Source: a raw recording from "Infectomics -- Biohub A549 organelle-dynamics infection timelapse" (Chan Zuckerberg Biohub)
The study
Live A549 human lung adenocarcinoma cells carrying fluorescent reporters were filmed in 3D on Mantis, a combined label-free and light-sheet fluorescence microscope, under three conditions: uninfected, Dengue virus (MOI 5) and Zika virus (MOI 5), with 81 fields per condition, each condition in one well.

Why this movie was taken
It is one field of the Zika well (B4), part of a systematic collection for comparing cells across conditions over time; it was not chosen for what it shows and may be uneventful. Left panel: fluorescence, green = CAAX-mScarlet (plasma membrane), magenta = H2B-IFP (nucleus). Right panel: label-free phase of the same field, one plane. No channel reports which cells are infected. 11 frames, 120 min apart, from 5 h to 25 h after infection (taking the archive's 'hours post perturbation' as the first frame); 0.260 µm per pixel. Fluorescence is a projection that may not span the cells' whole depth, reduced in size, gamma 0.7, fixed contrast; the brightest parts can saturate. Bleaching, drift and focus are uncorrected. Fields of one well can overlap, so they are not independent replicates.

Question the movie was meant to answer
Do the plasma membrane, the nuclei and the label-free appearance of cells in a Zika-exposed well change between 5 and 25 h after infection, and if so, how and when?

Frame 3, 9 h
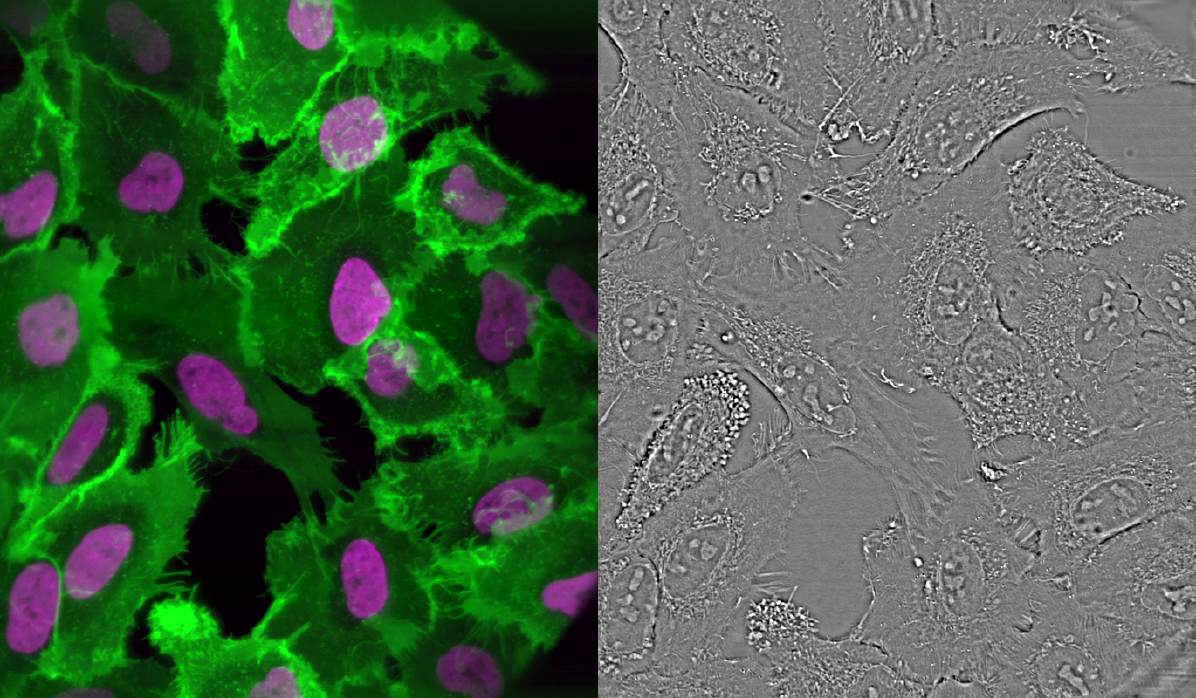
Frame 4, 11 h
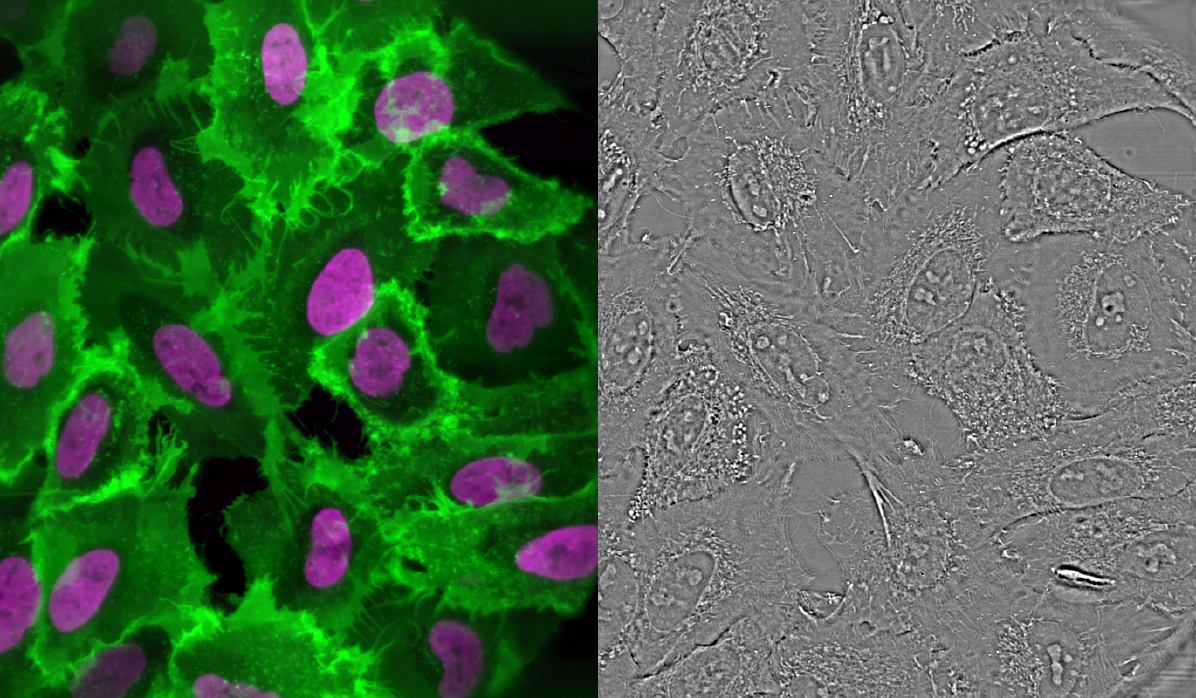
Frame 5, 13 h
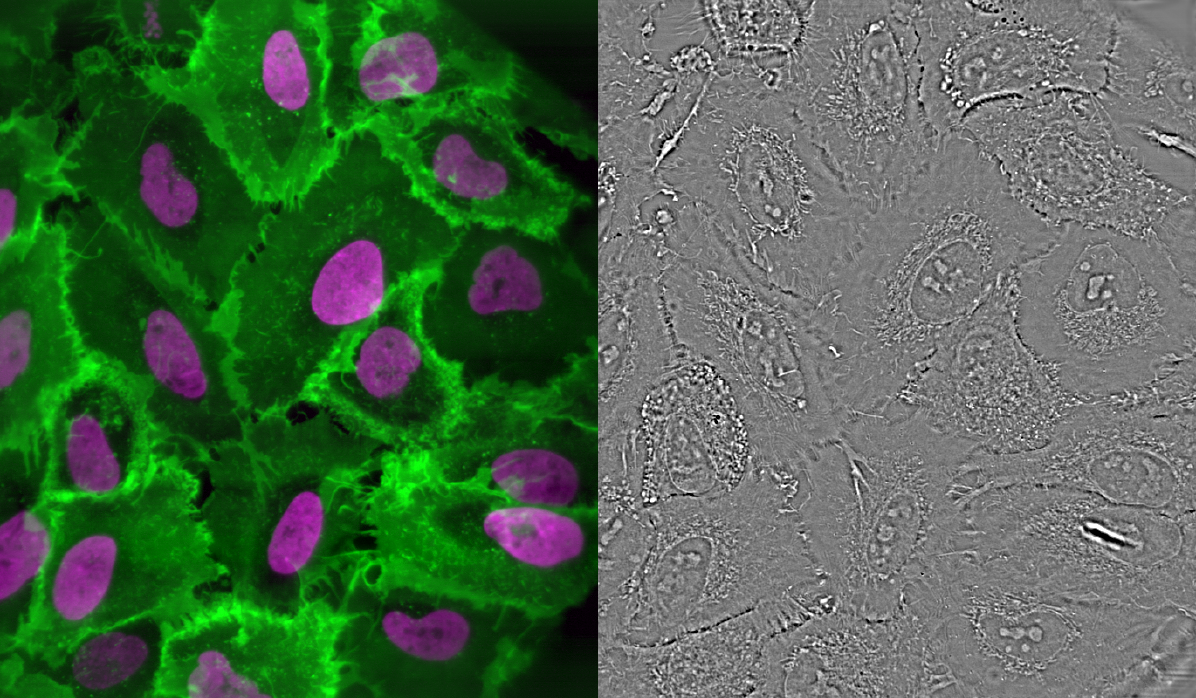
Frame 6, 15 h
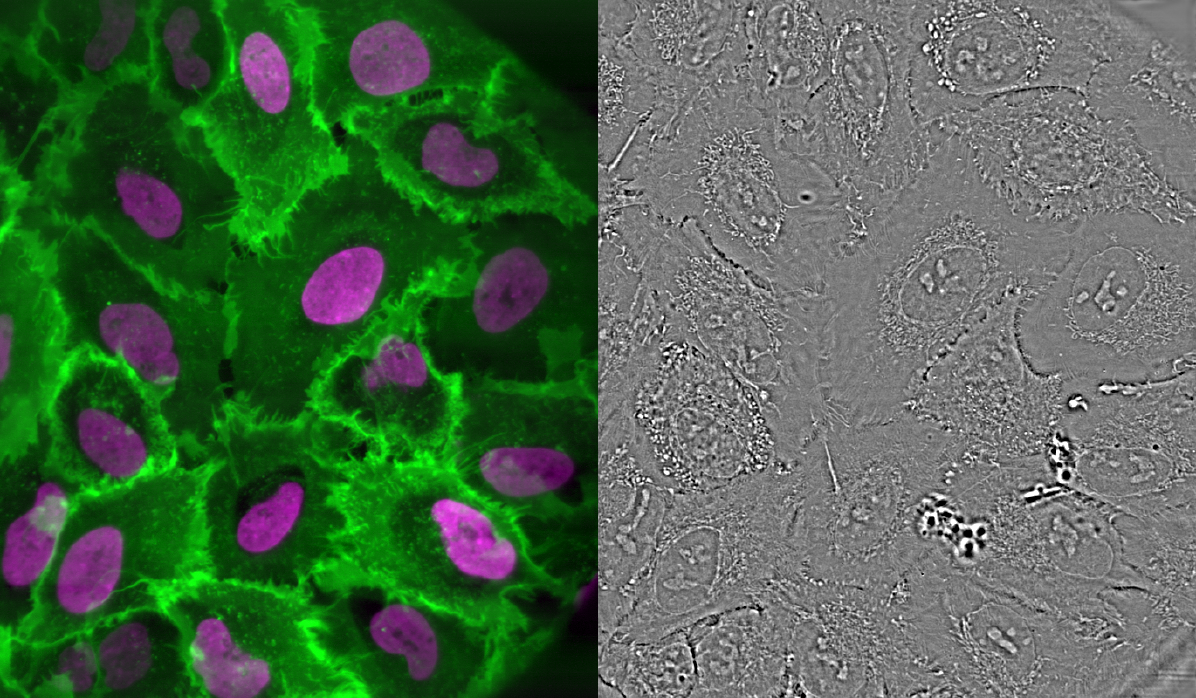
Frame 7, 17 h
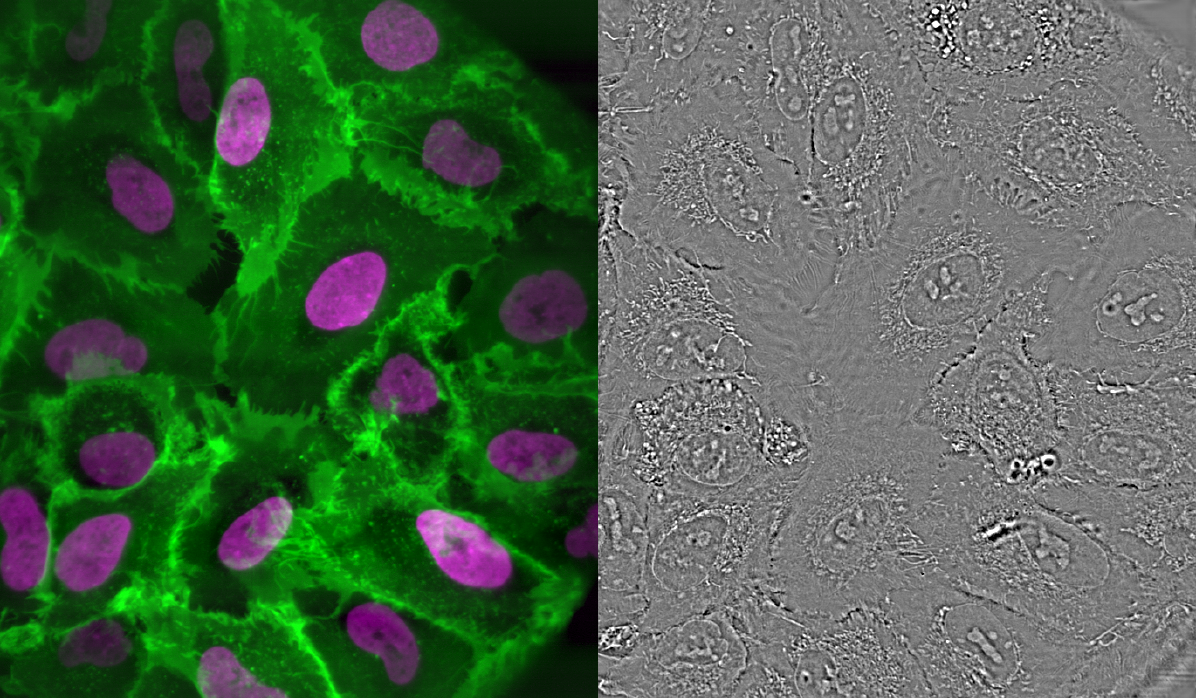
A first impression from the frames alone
One cell builds a heavy refractile load during the movie. Refractile bodies are sparse early, clustered by 11 h, ring the nucleus by 15 h and crowd it from 17 h onward, while the cell stays attached with an intact nucleus. This is a gain within one cell, unlike the vesicle-rich cell that was loaded from the start. Lipid droplets, swollen endolysosomes, and vacuoles are candidates; flavivirus infection can alter lipid stores and membranes in other work, but this cell's infection is unknown.

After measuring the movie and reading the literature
Bright bodies gather around one cell's nucleus
In a Zika-exposed well, 1 followed lung cell gathered bright granules around its nucleus between about 11 and 23 h while staying attached, and dark vacuole-like gaps were seen among them late on; what the granules are, and whether this cell was infected, are untested.

Three tests the biological claim needs could not be made: whether this cell is infected, what the bodies are, and whether they lie within the cell in depth. What follows is one cell's appearance.

The first reader was right that it gains refractile material. A large round-nucleated cell at the upper right stays attached through 11 of 11 frames while bright bodies collect round its nucleus: few at 5-9 h, a cluster at 11 h, a partial ring at 13-15 h, dense from 17 h. The very bright fraction of a perinuclear ring climbs from .015 to .074 at 23 h and is .066 at 25 h, against a median of .006-.017 for other cells; the target exceeds every other cell in 5 of 11 frames. Body area stays near 1 µm² while number rises.

Dark gaps between bright strands are visible from about 19 h, which the first reader did not separate. I cannot show they are a later stage: dark pixels rise alongside bright ones from 9-13 h, partly from the cell border and perhaps from side lobes, and large dark patches fall at 25 h. Watery vacuoles are an inference.

Could processing have made it? Frame-wide focus or an edge effect is unlikely because neighbours at the same edge stay low. Phase is one plane, so thickening or local refocus is not excluded; nucleoplasm contrast rises 79 to 144, mostly from 17 h, and the ring is truncated from frame 7. The early gain, at near-steady contrast, is safer than the late one. The fluorescence projection does not bear on it.

At 23-25 h, 18 of 67 nucleus-frames in two other Zika fields, 2 of 29 in Dengue and 0 of 57 in two uninfected fields pass the bright threshold. One cell in one of two other Zika fields follows a similar course. This leans towards a virus-associated change, but each condition is one well, nucleus-frames are not independent, dying cells are included, controls are sparser, and bright cells are already present at 5 h in both other Zika fields.

The best account is virus-associated change, about 50%. The nearest opened paper reports Zika-induced, paraptosis-like vacuolation in myoblasts; lipid-droplet effects are reported in both directions. The record has no paper, and the main Zika vacuolation paper could not be opened. What remains new is a label-free course in one cell of unknown infection. The deciding test is blind, density-matched, per-cell scoring in the full phase volume, with viral-antigen, lipid, lysosome and ER stains.

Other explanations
(1) Lysosome or lipid accumulation from stress, density or ageing of the cell, or from well differences, unrelated to infection: about 30%. For: large nucleus; cells loaded from 5 h; one well per condition; sparser control fields. Against: 0 of 229 uninfected nucleus-frames above the bright threshold, 0 of 15 uninfected tracks gaining. (2) Cell thickening, rounding or local refocus raising phase contrast: about 15%, and probably contributing to the late part. For: nucleoplasm contrast 79 to 144, late halo, bright and dark rising together. Against: clusters appear by 11-15 h while nucleoplasm contrast is 87-95, neighbours unaffected. (3) Debris or another cell lying above: under 5%; bodies follow the moving nucleus through many frames. (4) Dark gaps are reconstruction side lobes of bright bodies, not vacuoles: open; it would remove the vacuole reading but not the bright gain. (5) Replication compartment: a different cell in field_B_4_003005 has a CAAX-positive round inclusion indenting its nucleus, which may be one; the target shows none.

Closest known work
Nearest opened: PMC7508361 (passages): Zika-infected human myoblasts show caspase-independent, paraptosis-like vacuolation with ER changes at 48 h, citing Monel et al. 2017 for massive vacuolation. Same: vacuolated cytoplasm with Zika; differs: myoblasts, stained infection and electron microscopy, later time, no label-free single-cell course. Left as new: only a label-free 2-hourly course in one A549 cell of unknown infection. Monel et al. PMC5470047: tried, not available, so known only through that citation. PMC7381349 (opened passages): section heading says Zika reduces lipid droplet number, measured in Huh-7 at 24 h; this goes against a droplet-gain reading, in another cell type. PMC12621716 (opened, only abstract passages returned): flavivirus infection raises cholesteryl-ester lipid droplets early; fits bright bodies. PMC11166935 (opened passages): label-free time-lapse of lipid droplets in SARS-CoV-2 infection; same kind of method, different virus. Search openings only, not opened: PMC9992922 (droplet accumulation, neural cells), PMC9555206 (Zika vacuoles as a signature of paraptosis), PMC10754076 (live imaging of perinuclear flavivirus compartments).

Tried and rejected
Claim of an ordered two-stage process (bodies about 6 h before vacuoles): withdrawn, since dark pixels rise from 9-13 h alongside the bright ones and large dark patches fall at 25 h. Automated gain score: counts given, but tracks not verified by eye and one top gainer in the main movie ends where a dying cell lies. Frame-wide focus or top-edge artefact: rejected by neighbours. CAAX holes: none seen, uninformative in a projection. Replication compartment in the target: no inclusion. Heavily loaded cell at the bottom of main frame 11: no traceable build-up, not counted. Not run: blinded per-cell scoring, density-matched controls, a bright/dark score corrected for nucleoplasm contrast; full phase volume and stains unavailable. Three of eight listed movies not opened (limit of five).

